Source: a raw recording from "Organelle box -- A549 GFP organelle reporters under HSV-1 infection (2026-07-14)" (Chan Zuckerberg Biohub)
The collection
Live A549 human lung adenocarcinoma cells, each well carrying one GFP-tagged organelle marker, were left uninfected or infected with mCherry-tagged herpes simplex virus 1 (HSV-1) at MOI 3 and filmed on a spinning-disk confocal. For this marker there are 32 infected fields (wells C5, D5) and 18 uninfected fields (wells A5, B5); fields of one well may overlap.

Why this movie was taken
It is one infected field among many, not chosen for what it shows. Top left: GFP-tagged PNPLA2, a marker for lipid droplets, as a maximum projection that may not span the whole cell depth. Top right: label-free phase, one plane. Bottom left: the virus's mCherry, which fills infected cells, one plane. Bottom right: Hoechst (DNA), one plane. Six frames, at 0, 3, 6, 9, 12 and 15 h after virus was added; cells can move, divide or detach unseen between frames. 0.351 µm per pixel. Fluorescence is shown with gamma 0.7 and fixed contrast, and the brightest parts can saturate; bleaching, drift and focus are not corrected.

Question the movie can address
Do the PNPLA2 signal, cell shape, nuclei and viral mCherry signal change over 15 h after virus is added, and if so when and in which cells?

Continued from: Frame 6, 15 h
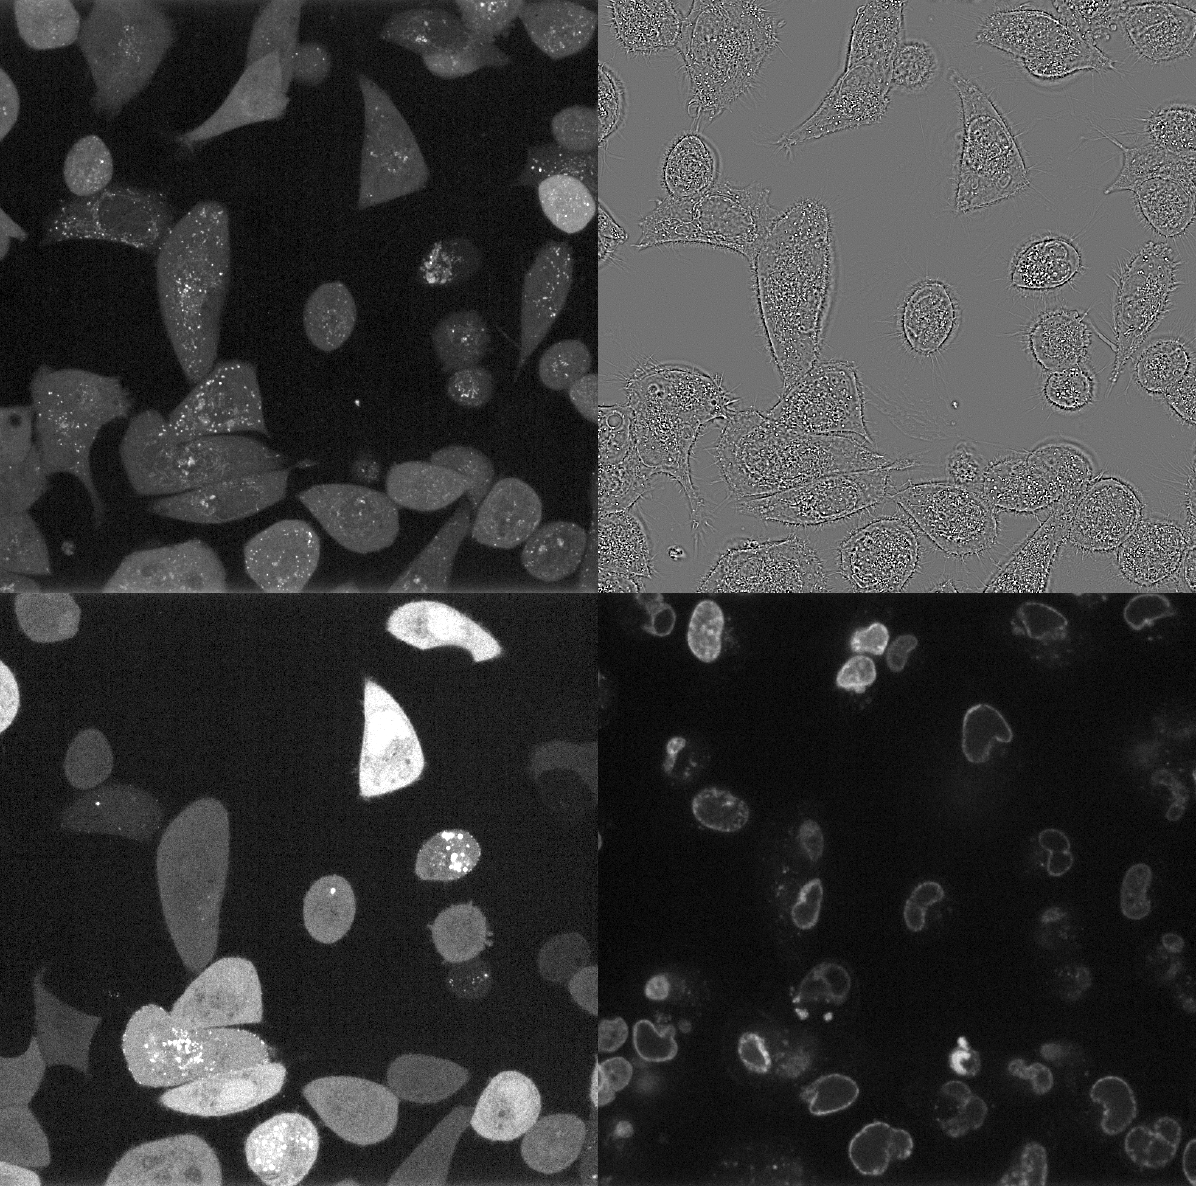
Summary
HSV-1 delivers its genome to the nucleus, and viral replication there can displace host chromatin before enough reporter builds up to see. At 0 h, mostly spread A549 cells carried very different amounts of PNPLA2-decorated puncta. By 3 h many had begun to withdraw from their neighbours, with only a trace of mCherry in one rounded cell; withdrawal was greatest between 3 and 6 h, and by 15 h the covered area had fallen by about 40%. Uninfected fields instead filled in. The reporter was plain in two cells and weak in a third at 6 h, in about fifteen by 9 h, and kept rising and appearing in more cells to 15 h; the earliest cell stayed dim. Nuclear hollowing accompanied expression: the triangular cell's Hoechst was a rim by 9 h and enclosed a nucleus about 30% larger at 12 h, consistent with expanding replication compartments. The lipase kept its puncta in many infected cells and formed curved threads in some, clear by 9 h and most striking at 12 h, then mostly lost here by 15 h. Rounding was partly reversible, and most cells stayed attached. Unequal viral uptake or speed of infection probably explains the staggered onset. PNPLA2-GFP reports lipase location, not lipolysis or lipid content.

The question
Largely answered for mCherry, shape and nuclei, less so for PNPLA2. Viral mCherry rises from none at 0 h and a trace at 3 h to near saturation in the brightest cells at 15 h. Nuclei become indented at 3 h, and hollow rims are clear at 9–15 h, overwhelmingly in expressing cells; mCherry-negative and uninfected nuclei stay mostly filled. Cells retract from 3 h, before obvious reporter, and some re-spread later. Retraction recurs in two other infected fields, one from a second well, and is absent from three uninfected fields, so it goes with virus exposure, though handling differences between wells remain possible. Bright PNPLA2 puncta weaken over time in infected and uninfected fields alike, so that decline cannot be assigned to virus. Three-hour gaps and changing cell thickness limit tracking and intensity comparisons.

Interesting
1. PNPLA2 gathers into juxtanuclear threads in cells ranging from no detectable mCherry (9 h) to strong expression (12 h), mostly gone here at 15 h. Similar threads in a second infected well partly persist to 15 h; the uninfected fields checked show only faint rims and networks. In infected fibroblasts, microtubules form thick bundles around the juxtanuclear region (PMC7948757), so the lipase may lie on ER or Golgi, or on droplets, gathered along them. The change is fairly clear, its cause uncertain. Faster imaging with a neutral-lipid dye and ER, Golgi and microtubule markers would test this.

2. A few infected cells accumulate bright mCherry granules, while others stay smooth. In the droplet-packed sphere they arise with the reporter and largely avoid the lipase puncta, which argues against pre-existing autofluorescence and droplet bleed-through. Reporter aggregates, viral assemblies or lysosomes holding reporter remain possible. Capsid staining, LAMP1 and unlabelled virus would separate these.

3. A pair of cells with bright, filled nuclei and diffuse, puncta-poor PNPLA2 stays mCherry-negative to 15 h. Cell state might delay infection, or they may simply have received no virus. Confidence is low: at least one other puncta-poor cell expresses mCherry. Scoring 0 h puncta and DNA content against onset across all fields, with ICP4 staining, would test it.

